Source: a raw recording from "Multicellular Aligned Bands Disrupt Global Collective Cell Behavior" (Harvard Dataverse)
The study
The authors confine primary pig aortic valve interstitial cells to microcontact-printed circular collagen islands, nominally 400 µm across, on polyacrylamide gels of about 20 kPa, and study how the cells behave collectively. The cell type is inferred from the paper; the files are unlabelled.

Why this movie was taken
It is one of several untreated islands in standard medium (DMEM, 10% FBS), each revisited about daily to follow it over culture days 1-4. Separate experiments used closer time-lapse or calcium depletion. Here there is one panel, grey 10x phase contrast, with no fluorescent marker shown; about 1 µm per pixel (inferred). The four frames are at 0, 27.4, 50.8 and 80.1 h; frame 1 is about 24 h after seeding. Single cells cannot be followed between frames. The island was relocated and cropped each day, so position, focus and contrast vary; black margins lie outside the camera field. Background was evened out and one fixed contrast applied. Per the paper, medium was changed every 48 h and a caspase dye (not shown) was added before imaging.

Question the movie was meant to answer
What, if anything, changes in the arrangement, shape and coverage of cells on a confined circular island over successive days?

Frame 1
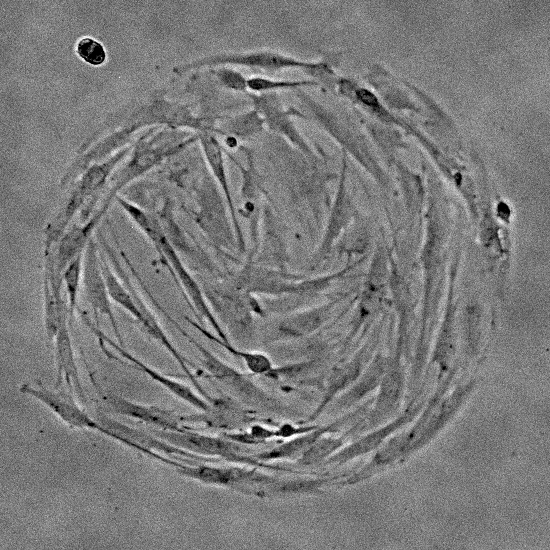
Valve interstitial cells are the fibroblast-like cells that maintain the collagen-rich matrix of the aortic valve leaflet. Here pig cells sit on a printed collagen disc, which they grip through integrins. The surrounding bare polyacrylamide offers almost no adhesion, so the disc's edge becomes the tissue's edge. In other work, such cells pull on their matrix with actomyosin, transmit tension through neighbours, and can become contractile myofibroblasts on stiff substrates. The series asks whether this confined collective keeps its arrangement, cell shape and coverage over days.

About a day after seeding, the cells have already spread and built a nearly complete, circular community. Along the rim they lie end to end, bending with the boundary, probably because an edge cell can extend only along or into the adhesive area. Inside, order is more local: slender spindles cross one sector obliquely in parallel, while broader, flatter cells fan across others. Cell-poor gaps between the spindles suggest incomplete coverage, though very thin lamellae give little phase contrast. One rim cell projects a tapered end past the circle. A few compact, rounded cells or bodies could be dividing, dying or weakly attached; without the caspase signal, this frame cannot distinguish them.

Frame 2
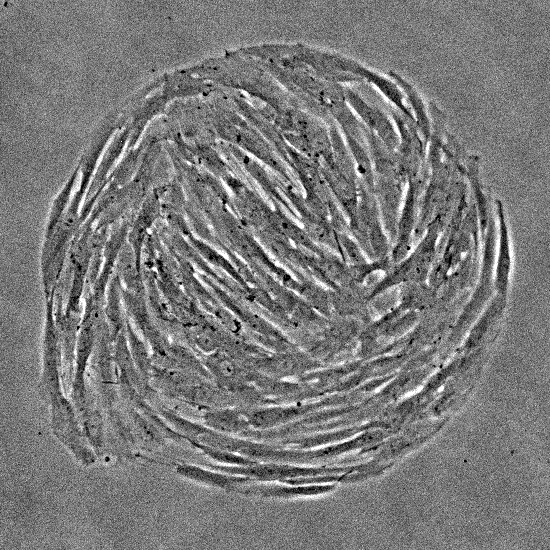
The cells have filled and ordered the island: a loose community has become a crowded sheet of aligned spindles. In 10% serum, division probably supplied much of the extra density, with continued spreading, though daily frames catch neither. The broad, flat cells of the upper interior and the cell-poor gaps between the oblique spindles have given way to narrow, closely packed cells, so the oblique order once limited to one sector now spans the centre. Crowded elongated cells probably align by steric contact and by pulling along shared axes.

The rim cells still follow the boundary, in several concentric layers. That circumferential order cannot match a straight central band everywhere, so cell directions turn sharply at two places: one right of the centre, where cells converge most abruptly, and one at the upper left, close to the rim layers. Each has the half-turn of a +1/2 defect. In other work, spindle-shaped cells cultured in a disc settle into just such a pair (PMC8767198). Here the two lie at unequal distances from the centre, so the pattern may not have reached a balanced state. Bright seams may be narrow gaps or halos from thicker cell edges, and focus differs. The footprint stays about the same, so the adhesive boundary still holds.

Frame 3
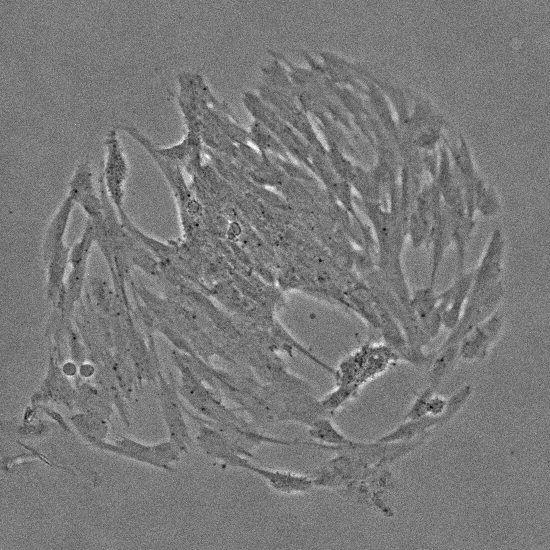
Within about 23 h the sheet has torn open and lost coverage, reversing the earlier filling. Large cell-free windows now lie right of and below centre and at the upper-left margin, where one bite opens through the rim; a stretch of the lower rim is missing too. They look as blank as the bare gel, so weaker contrast alone cannot explain them. Their smooth, concave edges and the thin cells strung across them suggest a tissue under tension, probably from actomyosin pulling until cell-cell or cell-collagen attachments failed. Death, collagen loss or disturbance during a medium change could contribute; a day's gap hides the order.

The damage is uneven. The oblique central band persists with nearly the same direction, whereas the layered rim is reduced in places to single strands. The upper-left windows opened almost exactly where directions had turned sharply a day before, perhaps a weak point. The windows right of centre fit that idea less well: they lie well below the earlier convergence, and cells still converge in intact tissue between them and the rim. A granular cell bridging two openings may be retracting or dying, and similar granular cells sit on the thinned rim strands. The paired round cells at lower left could be new daughters or detaching cells. Frayed material beyond the lower margin suggests peeling.

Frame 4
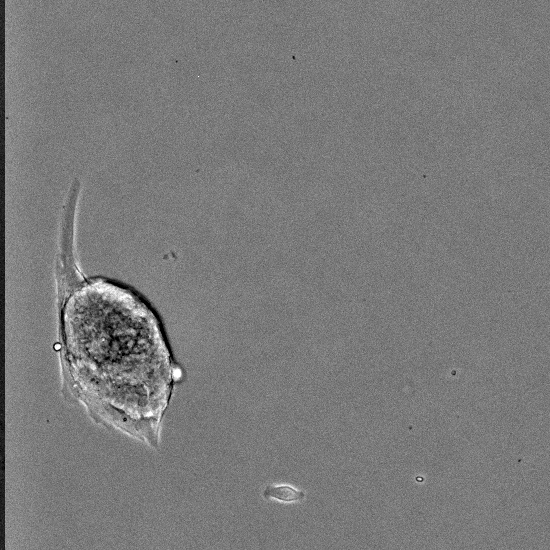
The torn sheet has collapsed into a compact, thick cell mass, leaving most of the former disc bare. The remaining tissue covers roughly a tenth of its earlier area, and its strong phase contrast and poorly resolved interior suggest cells piled many layers deep. Actomyosin tension probably overcame adhesion to the collagen while cell-cell junctions, likely cadherin-based, held: the cells drew together rather than scattering. Pig valve interstitial cells also form layered aggregates in other cultures (PMC3482191). The collapse supports the earlier reading of a sheet under tension; death alone would be less likely to leave so smooth and cohesive a mass.

A tapered strand and a thin skirt of flattened cells still seem to anchor one side, perhaps near the old rim. Their outer margin is straighter than the former rim curve, as a taut edge between a few remaining attachments would be, though recropping prevents exact matching. One small spindle remains isolated. Cells have not refilled the cleared area, so its collagen may have been stripped away. Flow during a medium change could have helped peel or fold the sheet, but at the same hour two other untreated islands still held broad, attached discs, so culture age alone does not force this outcome. The dark core may reflect thickness or death, and cell loss cannot be measured.

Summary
Valve interstitial cells grip printed collagen and pull on it and on each other, so the island's form depends on adhesion balancing actomyosin tension. At 0 h, about a day after seeding, spread cells already followed the rim, while the interior held mixed spindles, flat cells and gaps. By 27.4 h the island was a crowded sheet: concentric rim layers surrounded an oblique central band, and cell directions turned sharply at two half-integer defects, one right of centre and one near the upper-left rim. Division and spreading probably filled it. By 50.8 h (labelled 53 h) smooth-edged openings had broken the sheet and thinned the rim, though the central band remained. By 80.1 h one compact, thick mass covered roughly a tenth of the former area, with a tapered strand, a thin skirt and one isolated spindle nearby. Tension probably overcame adhesion to the collagen while cell-cell junctions held. Death, collagen loss or fluid flow may have contributed, and daily frames miss the trigger.

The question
Arrangement, shape and coverage all changed, and not in one direction. From 0 to 27.4 h coverage rose to nearly complete, broad cells gave way to packed spindles, and local order became island-wide. At 50.8 h coverage fell through tearing, while central alignment largely survived. At 80.1 h the circular sheet was gone and individual shapes within the mass could not be resolved. The movie answers clearly that the island fills, orders, tears and collapses. It answers only partly how: force, death and adhesion were not measured, and daily intervals hide the sequence. Three other untreated islands also filled and aligned by about 27 h. One of them, with a spill of cells beyond its disc, was torn at 50.8 h; the other two were still attached discs, with only local openings, at 80.1 h. Filling and ordering therefore look common, while the timing of failure varies; four islands cannot show how often a sheet collapses.

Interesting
1. The central band runs along nearly the same oblique axis at 27.4 and 50.8 h, and the spindles of one sector already lay within a few degrees of it at 0 h. Early alignment may seed later order. I am confident that the axis persists, less so of its origin. Hourly orientation maps across many islands would test this.

2. At 50.8 h the upper-left openings lie at the place where directions had turned sharply at 27.4 h; those right of centre lie well away from the other such place. By eye, later notches in the three other islands also sit near earlier points of convergence. Such zones may concentrate stress or have weak junctions. Confidence is low, since only part of the tearing fits. Compare rupture sites with mapped defects, traction and monolayer stress, and check whether mild myosin inhibition delays tearing.

3. Cells had not refilled the cleared area at 80.1 h, yet one short spindle sits apart, perhaps on the former disc. The retreating tissue may have carried off most collagen and left patches, or the cells may favour cohesion over spreading. The lack of refilling is clear; its cause is not. Image fluorescent collagen throughout, then reseed cleared islands.

